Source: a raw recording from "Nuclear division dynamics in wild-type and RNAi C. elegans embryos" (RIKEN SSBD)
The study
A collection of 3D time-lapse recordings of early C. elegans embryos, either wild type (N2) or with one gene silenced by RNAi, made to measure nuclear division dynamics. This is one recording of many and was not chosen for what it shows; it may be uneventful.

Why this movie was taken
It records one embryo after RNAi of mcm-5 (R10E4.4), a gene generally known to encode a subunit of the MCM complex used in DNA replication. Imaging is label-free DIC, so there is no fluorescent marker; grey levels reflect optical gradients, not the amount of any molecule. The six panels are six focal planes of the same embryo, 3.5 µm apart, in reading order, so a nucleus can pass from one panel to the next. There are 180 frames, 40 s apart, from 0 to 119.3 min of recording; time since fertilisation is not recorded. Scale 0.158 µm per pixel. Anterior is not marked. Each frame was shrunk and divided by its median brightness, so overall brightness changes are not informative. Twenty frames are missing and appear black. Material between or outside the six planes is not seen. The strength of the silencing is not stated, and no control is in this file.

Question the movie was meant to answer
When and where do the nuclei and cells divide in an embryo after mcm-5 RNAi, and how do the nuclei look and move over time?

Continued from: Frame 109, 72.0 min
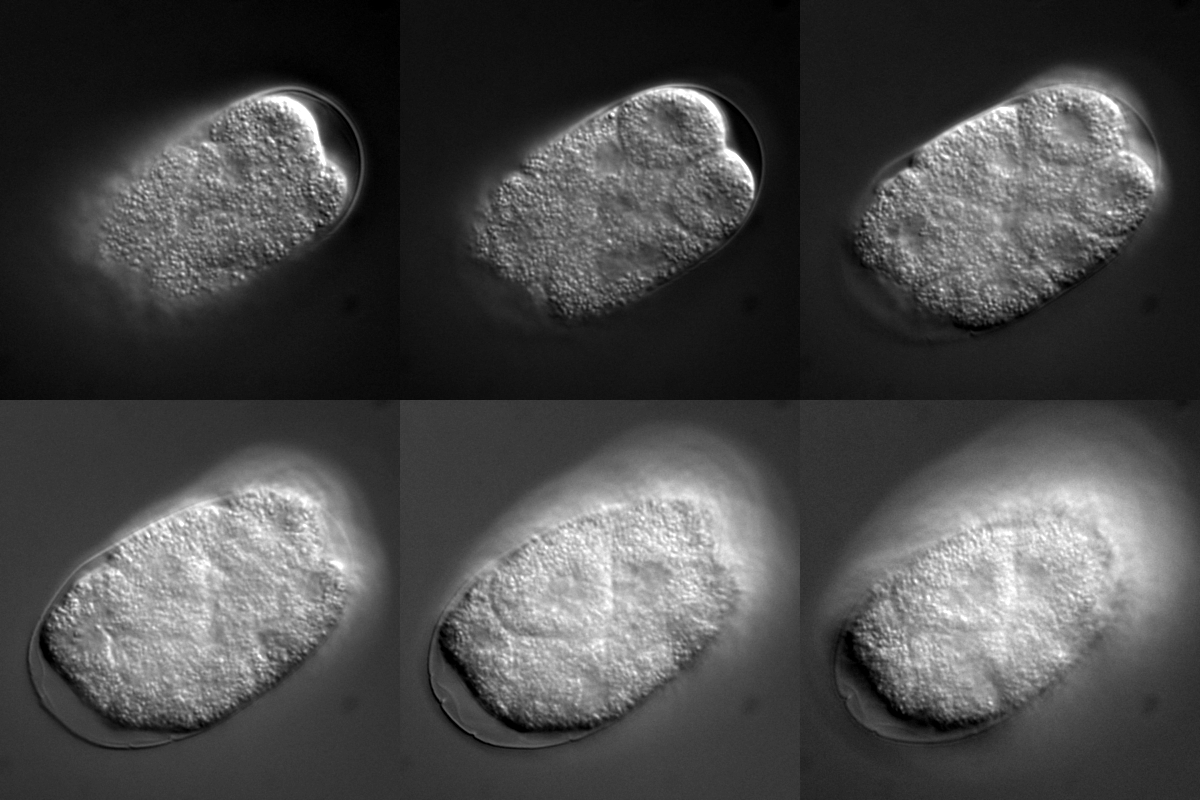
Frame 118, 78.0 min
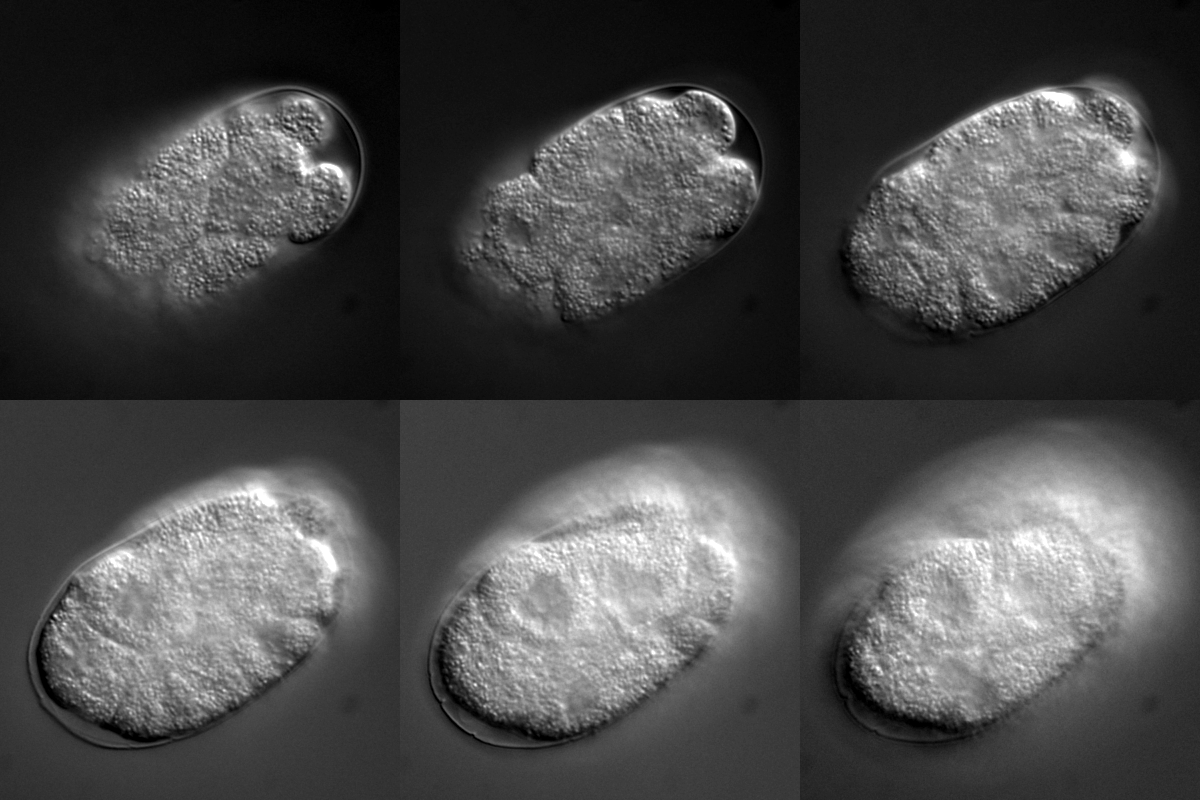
The AB descendants now enter another round of mitosis almost together, while posterior and deep cells remain in interphase. At 74.0 min round, clear nuclei are visible in several mid-embryo and anterior cells. By 76.0–77.3 min most have lost their edges or spread into soft granule-poor zones, fitting envelope breakdown. These cells round up as mitotic tension probably rises, opening clefts along both flanks.

The old notch between the two anterior cells stays shallow until about 76.0 min, then deepens. Between 77.3 and 78.0 min the anterior tip abruptly pinches into a separate rounded lobe, probably cytokinesis, though the furrow is not seen to close. This comes about 20 min after the last anterior clefts opened, so the AB branch keeps cycling, perhaps more slowly than at first.

Near the posterior pole a nucleus sharpens and stays rimmed through 78.0 min, perhaps P3's; a deeper cell also keeps a large, round nucleus. P3 is only about 13 min old, so its delay cannot yet be judged.

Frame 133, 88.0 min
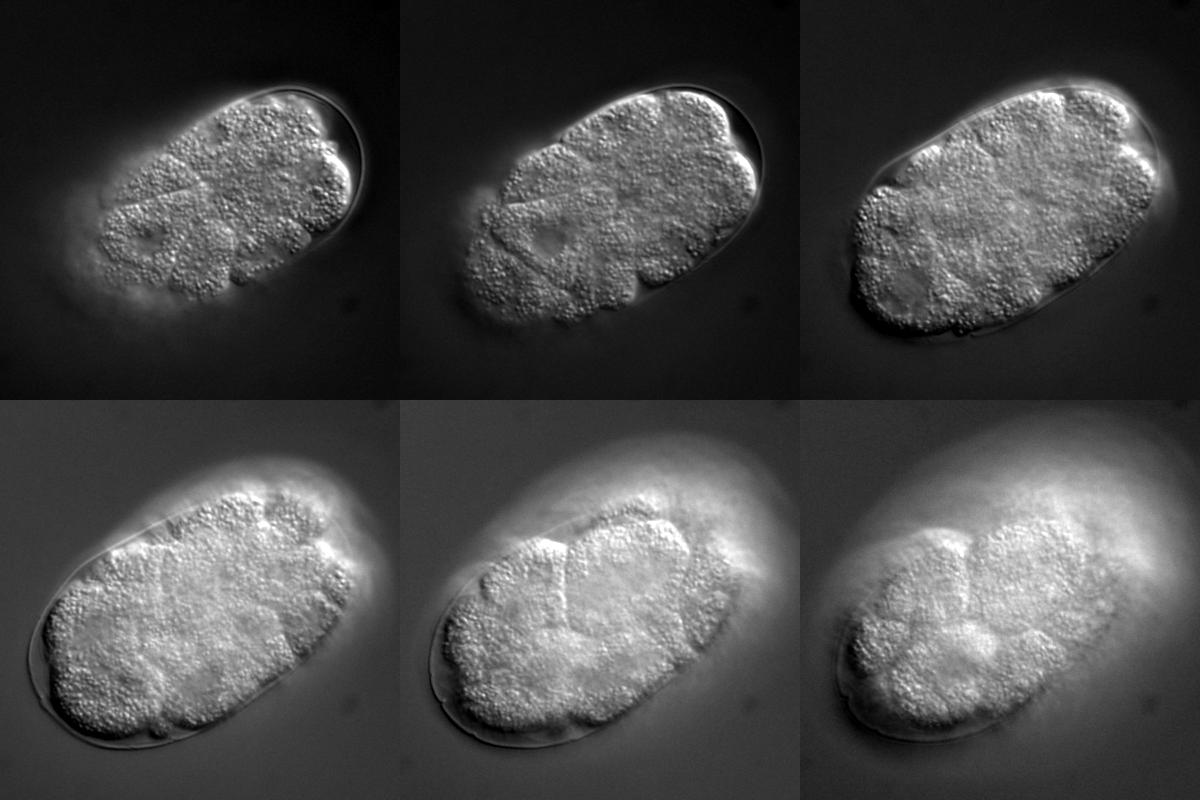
The AB descendants finish this round and repack, while deeper, slower cells follow them into mitosis. The anterior lobes stay deeply cleft and rounded through about 82.6 min, then flatten into a nearly continuous front by 86.6–88.0 min, probably as cortical tension falls after cytokinesis.

The large, round nucleus in the deep posterior cell becomes a broader, soft granule-poor zone as the cell rounds at 80.0–81.3 min, then disappears, fitting envelope breakdown. By 88.0 min a small cell lies at that end beside fresh-looking borders, so this cell has probably divided, although no furrow is seen to close. The long border on its anterior side sharpens from 81.3 min, but its notch was already present, so it is probably an older contact.

A flank cell rounds around a large oval clear zone at 82.6–84.6 min, perhaps also in mitosis. By 88.0 min a neighbouring shallow posterior cell holds a compact, sharply rimmed nucleus. A smooth area near the posterior pole may be P3's nucleus; about 20 min old, P3 has not visibly divided.

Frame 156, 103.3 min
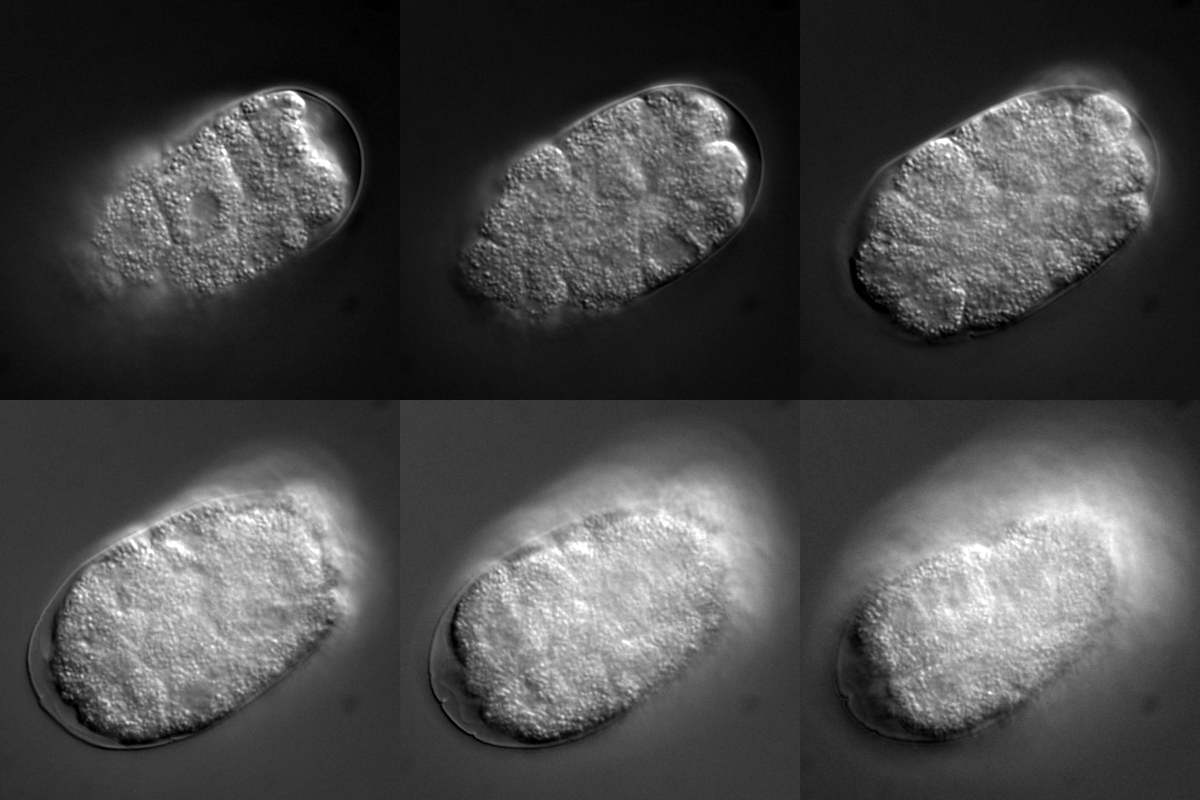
Two slow posterior cells enter mitosis together, and at least one divides by 103.3 min. In the shallow posterior cell, the sharply rimmed nucleus of 88.0 min gives way to a broad, soft zone by 90.6 min. The cell then rounds up within a smooth outline through 96.0 min, fitting envelope breakdown and rising cortical tension. Beside the posterior pole, a cell that may be P3 enlarges its granule-poor area and is round with a wide clear centre from 96.0 to 99.3 min. By 101.3–102.0 min a smaller round cell beside a second lobe occupies that place, and by 103.3 min it has a sharp border, so this cell has probably divided; its furrow fell in a gap of missing frames. If it is P3, its cycle lasted about 35 min, but its identity was not followed securely, so this adds little to the case for germline delay.

A rimmed nucleus in a mid-embryo cell at 103.3 min shows an intact envelope; it may belong to a daughter of the shallow cell. Anterior AB descendants round up again from 93.3 min and are deeply cleft by 103.3 min, suggesting another round of division, while the deeper clefts flatten as those cells pack together.

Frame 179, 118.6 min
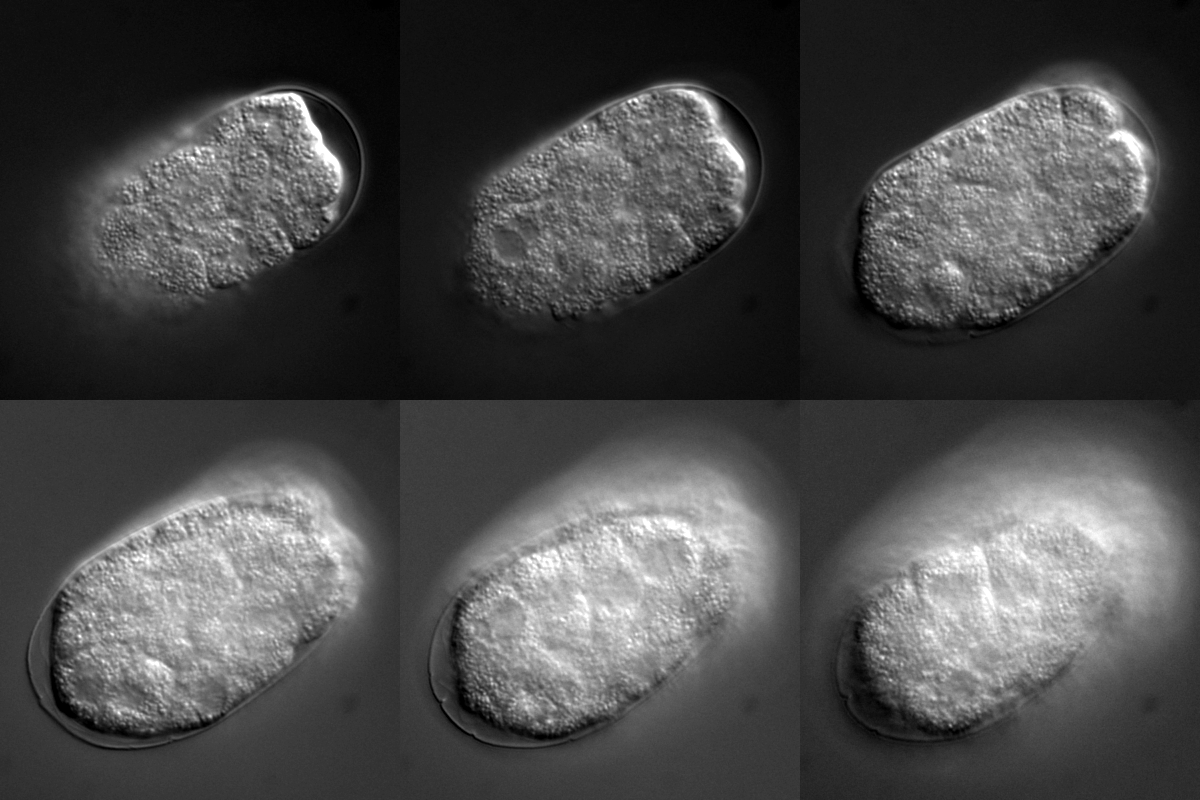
Another loosely grouped round of mitosis passes through the mid-embryo and posterior cells, which then repack. The rimmed mid-embryo nucleus of 103.3 min loses its edge by 106.0 min, fitting envelope breakdown. Flank cells round up around soft granule-poor zones at 108.6–113.3 min, and deep clefts open on both sides, probably from mitotic tension mixed with new furrows. By 118.6 min these clefts have mostly closed and the anterior lobes have flattened to a shallow notch. Compact, rimmed nuclei appear in posterior cells, so envelopes have probably re-formed after division, although I see no furrow close.

Where I placed P3's daughter, a larger round cell bulges at 110.6–113.3 min, and only a small rounded profile remains by 118.6 min. Wild-type P4 would stay undivided much longer, so my P3 division and its 30–35 min cycle are now uncertain.

The embryo still consists of rather large cells, whereas wild type would probably be more finely divided this long after first cleavage. Slowed but continuing cycles fit MCM-5 loss; DNA content remains unknown.

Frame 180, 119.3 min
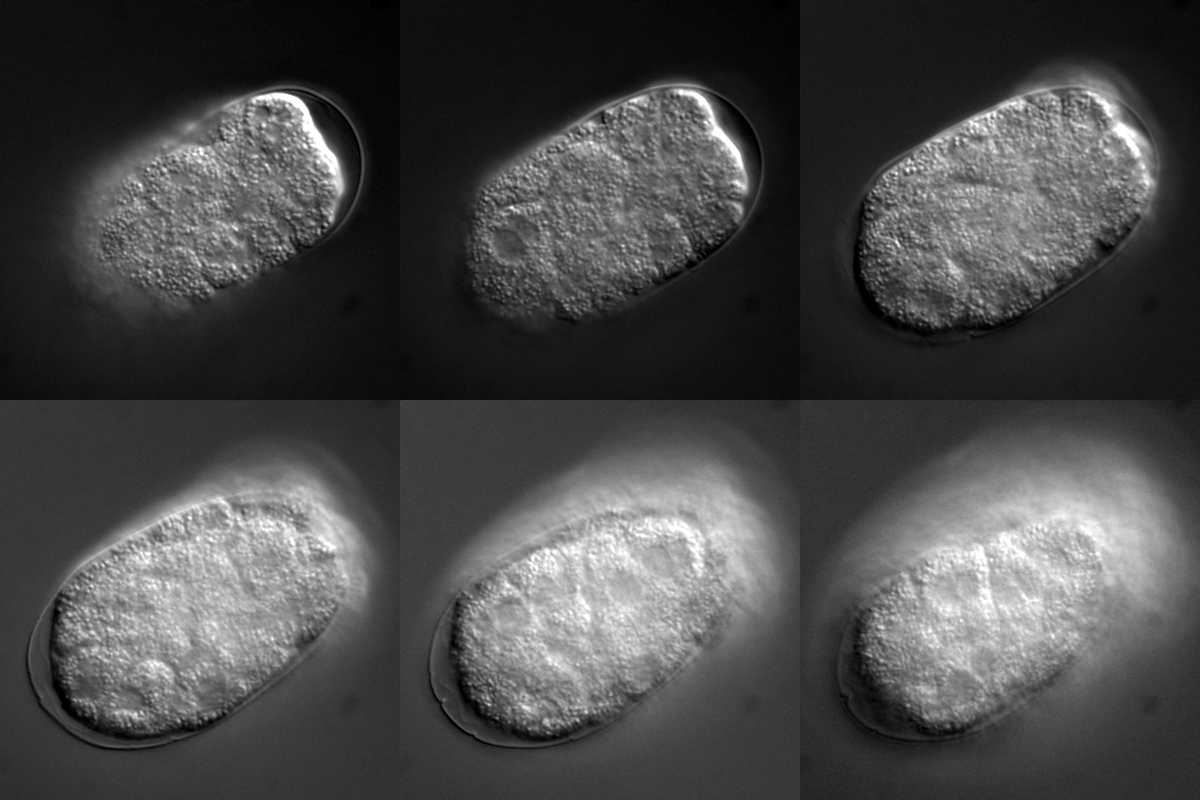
The embryo ends the recording still repacking after its latest round of divisions, with no new division in these 40 s. The anterior cells flatten further against one another: their notch becomes shallower and the free front smoother, and a small indentation along one flank also fills out. This continues the closing of clefts seen at 118.6 min, probably as cortical tension falls and adhesion widens the contacts.

One shallow posterior cell keeps a compact, rimmed nucleus, so it remains in interphase. A deeper posterior nucleus has a slightly fainter edge, but a small shift in focus could explain this, so I do not call it envelope breakdown. The long border between deep cells persists, as expected of an established contact.

The embryo has therefore not visibly arrested by two hours. Early P1 lateness remains the best evidence for a replication checkpoint response; later cycle lengths are less secure because lineages could not be followed reliably.

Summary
The embryo divides by rapid maternal cycles, in which nuclei replicate DNA, lose their envelopes and segregate chromosomes before actomyosin furrows cut the cells. The pronuclei meet (0–1.3 min) and move centrally (2.7 min), and a larger AB and smaller P1 are separated by 10.7 min. AB never shows the large, clear nucleus of wild type, yet elongates in anaphase at 23.3–24.0 min. P1 keeps an intact-looking nucleus until about 27.3 min and divides only at 32.0–32.7 min. ABa furrows at 39.3–40.7 min, probably with ABp. A deep mid-embryo cell, EMS or an ABp daughter, enters mitosis near 50.7 min and divides by 56.7 min, together with an anterior AB granddaughter. The probable P2 enters mitosis at 58–60 min and divides unequally at 64–68 min. AB descendants start another nearly synchronous round at 76–78 min. Later rounds are looser, and cells repeatedly round up, then flatten together. The embryo has not visibly arrested by 119.3 min. Polarity, spindles and cytokinesis therefore largely work; nuclear re-formation in the early AB branch and timing in the P lineage are most affected. MCM-5 loss could cause both by impairing replication, but DNA was not seen.

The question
The movie answers this partly. Early divisions are clear: the zygote divides at about 9–10.7 min, AB furrows from about 24.0 to 25.3 min, P1 at 32.0–32.7 min, and ABa from 39.3 min. AB's cycle, about 15 min from furrow to furrow, is close to the 13–14 min of two wild-type recordings; P1's, about 23 min, far exceeds their 16 min or so. P2's unequal division (64–68 min) is fairly clear, though its identity is inferred. EMS, P3 and later AB divisions are uncertain because cells could not be followed through depth. The pronuclei are round and meet normally. Nuclei are small and indistinct at 12.7–15.3 min and absent or hazy in AB and its daughters, yet round, rimmed nuclei appear in P1 and, from about 47 min, in several later cells. A second mcm-5 RNAi embryo shows the same long P1 lag, so the effect repeats, but two treated embryos and no DNA marker do not establish the mechanism.

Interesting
1. P1 divides about 7–8 min after AB, versus 2–3 min in two wild-type recordings, and about 8 min in a second mcm-5 embryo. A replication checkpoint acting more strongly in P1 could explain this, as described for other replication stress (PMC5058509). In other work partial MCM-7 depletion triggers this checkpoint while complete depletion does not (PMC4521082), so silencing here may be partial. I am confident of the lag, moderately of the cause. Co-depleting ATL-1 and CHK-1 should shorten it.

2. Small nuclear regions face each other across a sharply indented AB–P1 boundary at 12.7–16 min. Wild-type nuclei also re-form near this contact, so closeness alone means little; the indentation and poor nuclear outlines are what differ. An under-replicated DNA bridge might tether them. My confidence is moderate. Histone and membrane markers would reveal a bridge.

3. AB and its daughters lack clear nuclei throughout their cycles, whereas wild-type ones show large nuclei in the same focal planes, yet they divide nearly on time. Small, DNA-poor or malformed nuclei may fail to raise enough checkpoint signal to delay the AB lineage. I am confident of the missing nuclei, but not of the reason. Histone, nuclear-envelope and PCNA markers would test nuclear re-formation and replication.

